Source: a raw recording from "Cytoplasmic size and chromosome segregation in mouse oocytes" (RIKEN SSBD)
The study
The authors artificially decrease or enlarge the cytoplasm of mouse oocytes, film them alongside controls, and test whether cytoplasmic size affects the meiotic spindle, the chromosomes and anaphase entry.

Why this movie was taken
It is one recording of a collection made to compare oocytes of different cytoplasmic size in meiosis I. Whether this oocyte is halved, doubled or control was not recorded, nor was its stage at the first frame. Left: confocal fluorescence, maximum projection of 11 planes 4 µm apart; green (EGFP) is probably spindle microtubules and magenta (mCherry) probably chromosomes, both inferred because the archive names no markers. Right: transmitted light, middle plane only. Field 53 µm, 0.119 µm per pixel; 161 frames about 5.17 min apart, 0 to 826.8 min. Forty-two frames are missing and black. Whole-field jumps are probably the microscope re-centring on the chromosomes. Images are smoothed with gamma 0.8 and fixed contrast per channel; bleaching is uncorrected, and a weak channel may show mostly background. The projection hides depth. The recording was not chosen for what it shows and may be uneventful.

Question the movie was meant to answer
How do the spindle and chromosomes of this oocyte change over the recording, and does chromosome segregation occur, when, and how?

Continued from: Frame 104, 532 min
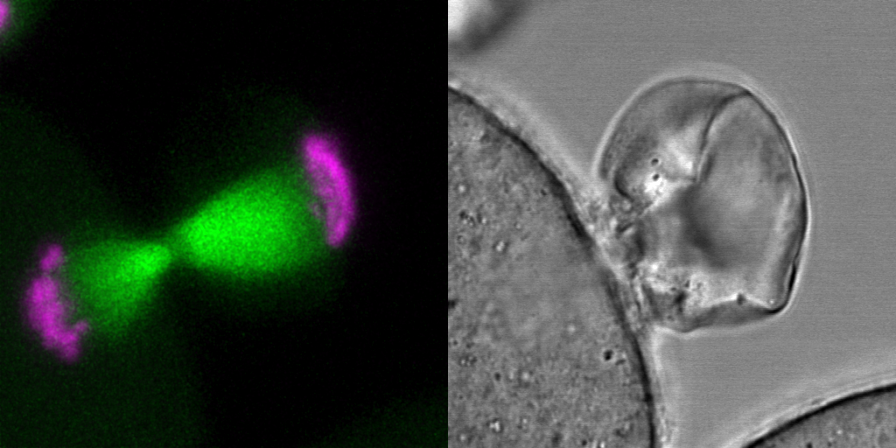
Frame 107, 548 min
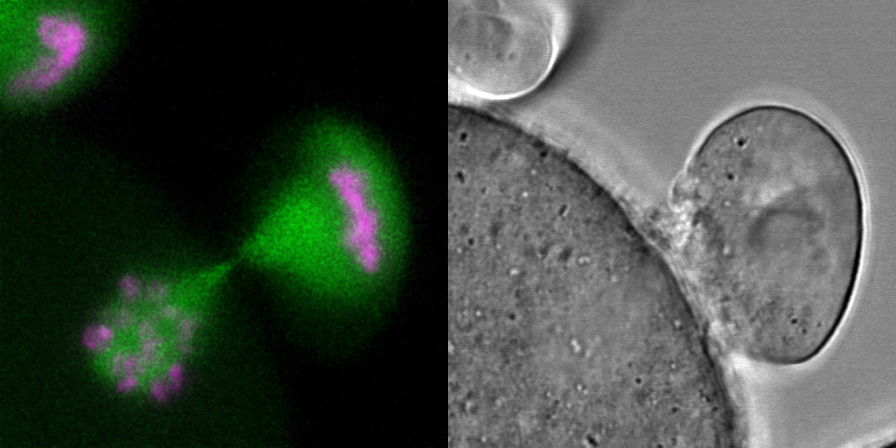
The oocyte is leaving telophase I and probably starting to assemble its meiosis II spindle. From 537 min its compact chromosome set breaks into separate bodies, and by 548 min these are scattered over a rounded microtubule array about 13 µm across. This confirms the loosening I described at 532 min. The chromosomes stay condensed and no nucleus forms, as expected if Cdk1 reactivates and microtubules regrow around chromatin. Overlap prevents a reliable count of 20 dyads.

The sets also draw closer, from about 35 to 30 µm, so the old spindle is probably shortening, with some tilt possible. Its oocyte half thins to a stalk entering the neck, where the waist falls to about 2 µm. Microtubules still cross it, so abscission is not shown.

In the polar body, the spindle dims while diffuse marker rises throughout the cytoplasm, probably released by depolymerization. Its chromosomes remain an arc. Its surface folds smooth out by 548 min, suggesting that cortical contractility is relaxing.

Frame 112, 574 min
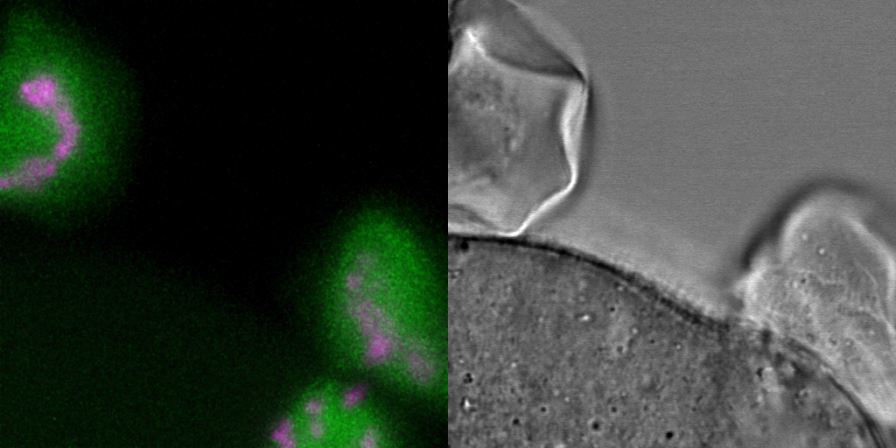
The oocyte has lost its visible microtubule connection to the polar body and is in prometaphase of meiosis II. The stalk across the neck disappears by 553 min. The polar body's remnant still tapers toward the neck at 558 min, then rounds up. Midbody microtubules probably disassembled with or before abscission, but membrane closure is not resolved.

The oocyte's array grows from about 13 to 16 or 17 µm by 558 to 563 min and brightens. Its condensed chromosomes separate, many near its margin, without a plate or focused poles; renewed Cdk1 activity and chromatin-driven nucleation probably underlie this. The two chromosome sets draw from about 30 to 17 µm apart by 563 min, but the array's centre nears the cortex only slightly, so rotation probably contributes.

The polar-body chromosomes dim and spread raggedly, perhaps through decondensation, tilt or fragmentation, while its surface folds again. A second chromosome-containing body beside this oocyte folds too; whether it came from this oocyte or a neighbour is unclear.

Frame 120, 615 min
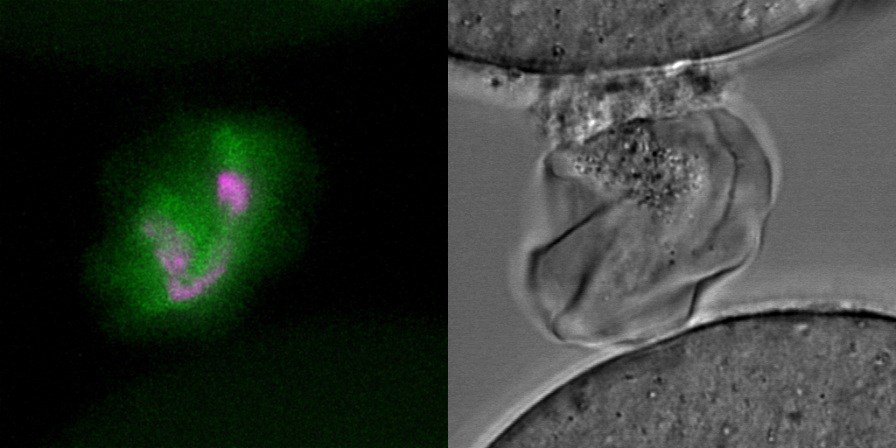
The oocyte remains in prometaphase II at 579 min: its condensed chromosomes shift slightly but stay scattered, many at the margin of the rounded microtubule array, with no plate. Only the array's rim is in view at 584 min, and by 615 min it cannot be followed, because the field has moved step by step onto the second chromosome-containing body.

That body keeps the same signature, a bright chromatin clump with a dimmer curved tail, which reshapes from a hook into a V by 615 min. It is about 28 µm long, mostly clear, and carries diffuse microtubule marker with faint brighter patches but no spindle. This suits a polar body whose spindle has disassembled, its chromatin perhaps partly decondensing or fragmenting. Its surface still folds, probably through cortical contraction or partial collapse.

At 584 min this body and the followed oocyte's own polar body lie along the same smooth oocyte edge, so the smooth cell beside it at 615 min is probably the followed oocyte. The body is already joined by granular material at 584 min, and this connects it to a second oocyte at 615 min, with a granule cluster facing it. It therefore more likely came from that neighbour, though detached debris could give the same appearance.

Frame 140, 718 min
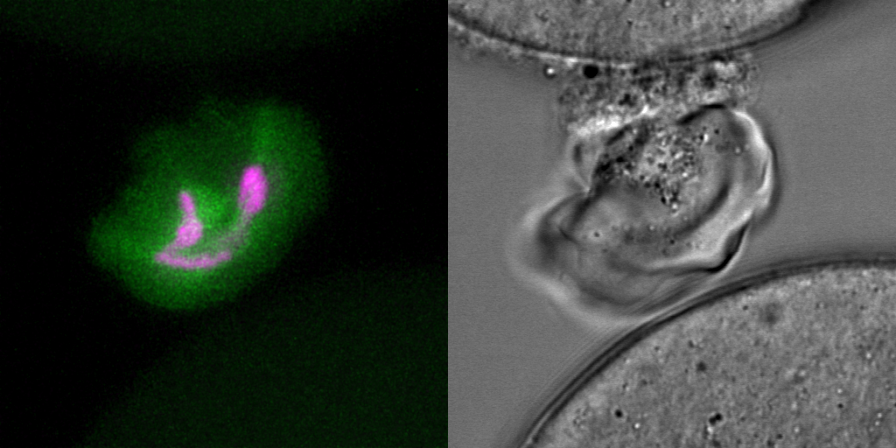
The polar-body-like body changes little, retaining its two-ended chromatin figure without rebuilding a visible spindle or dividing. Its clump and hooked arc persist throughout. The ragged arm narrows to a sharp rod ending in a knob, mainly between 682 and 703 min, but it blurs again at 713 min and the chromatin's total projected area stays near 75 µm². The arm is therefore more likely turning edge-on or changing depth than compacting. The steady area also weakens my suggestion of progressive decondensation or fragmentation.

The microtubule marker stays diffuse through the cytoplasm, with a brighter haze inside the chromatin's curve; fibres are not resolved, so this could be residual polymer or cytoplasmic protein.

A bleb beside the granular contact is present by 630 min and persists for at least 50 min, while the neighbouring surface indents. The body's fluorescent outline stays about 29 by 18 µm, so slow local cortical contraction is plausible, but overall shrinkage is not supported. The body remains close to the smooth oocyte, and its granular connection to the other oocyte persists, modestly supporting that origin. This oocyte's meiosis II spindle remains out of view, so its progress cannot be judged.

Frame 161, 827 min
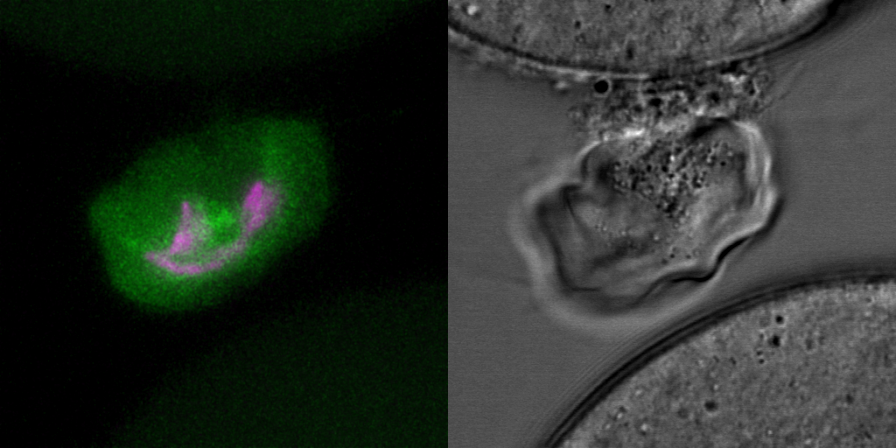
The polar-body-like body stays inert to the end of the recording: it keeps one connected clump-arc-rod chromatin figure and neither builds a bipolar spindle nor divides. Its clump and rod alternate between narrow and broad shapes, broader at 734, 791 and 806 min and narrower between, while their total projected area holds near 72 µm², so tilt or depth sampling probably explains this. The microtubule-marker haze inside the chromatin curve also fluctuates but persists, perhaps as residual polymer near chromatin.

The surface facing the smooth oocyte becomes scalloped by about 791 min, and a gap there opens to roughly 3 µm, mostly after 750 min. The body's outline area does not fall, so cortical slackening or the cells drifting apart is more likely than shrinkage. The granular attachment to the other oocyte persists, still favouring that origin.

For the followed oocyte, homolog separation began between 439 and 444 min and led to polar-body extrusion. Equal segregation and its later meiosis II progress remain unresolved. The smooth oocyte's exposed edge, probably this cell's, curves with a radius of roughly 40 to 50 µm. This is more than expected for a halved oocyte, but the short, deformable arc cannot separate control from doubled.

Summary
A mouse oocyte must discard half its homologs through a spindle built without centrioles. This oocyte begins in prophase I, with chromatin around its nucleolus. The germinal vesicle breaks down between 47 and 62 min, probably through Cdk1 activation. Microtubules increase sharply around the condensing chromosomes from 72 to 98 min, forming an array that changes shape and direction before bare, blunt ends appear by 305 min. The bivalents then shuffle in a broad central zone for about two hours, probably while kinetochore attachments are corrected. Homologs come apart between 439 and 444 min, presumably after APC/C activates separase, and form two sets by 450 min, when the cortex beside the spindle bulges. The sets are about 33 µm apart by 481 min, with one inside the polar-body protrusion. Its neck narrows until the microtubule bridge disappears by 553 min. The oocyte's chromosomes stay condensed and scatter over a new meiosis II array from 548 min, which leaves the field after 579 to 584 min. By 615 min the field shows another polar-body-like body, which stays inert to 827 min.

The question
The movie answers the question partly. Segregation clearly occurs in meiosis I: about 20 bivalents are intact at 439 min, more than 30 smaller bodies appear at 444 min on a spindle of unchanged length, two sets lie 15 µm apart at 450 min, and the gap widens at 455 min without visible laggards. The spindle lengthened to about 32 µm by 450 min; the chromosomes then reached its ends and separated farther through further elongation and outpocketing by 481 min. Frames at 481 to 532 min show one set in the polar body. Anaphase began about 6.3 to 6.6 h after envelope breakdown. Overlap prevents verification of equal segregation, abscission is unresolved, and meiosis II is lost from view. The cell's late outline, with a radius of roughly 40 to 50 µm, argues against a halved oocyte, but its size class is unknown, so this oocyte alone cannot test the effect of cytoplasmic volume.

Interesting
1. Anaphase starts from a chromosome band about 16 µm deep, with no tight plate seen. By the same measure, two other oocytes of this collection had bands of about 7 to 10 and 11 to 15 µm before separation. The checkpoint may tolerate imperfect alignment, as reported in other oocytes [PMC3898714]. Confidence is moderate, given tilt and missing frames. Kinetochore tracking with Mad2 imaging, with and without an Mps1 inhibitor, would test it.

2. The cortex is smooth at 444 min, but a folded, mostly chromosome-free outpocket lies beside the spindle at 450 min, before a set occupies the protrusion at 481 min. Two other oocytes of the collection bulge in the same way within about 5 to 10 min of homolog separation, and protrusion elsewhere follows anaphase onset as Cdk1 falls [PMC6168559]. Confidence is moderate that this is the nascent polar body and low for its cause. Membrane and F-actin imaging in full three dimensions, with formin or Ran inhibition, could decide.

3. The sets draw from about 35 to 30 µm apart between 532 and 548 min, while the oocyte's set disperses and the bridge thins. The oocyte may dismantle its old spindle while building the next. Confidence is moderate for the overlap and low for true shortening. Three-dimensional tracking, photoactivated tubulin and a Cdk1 sensor could test this.

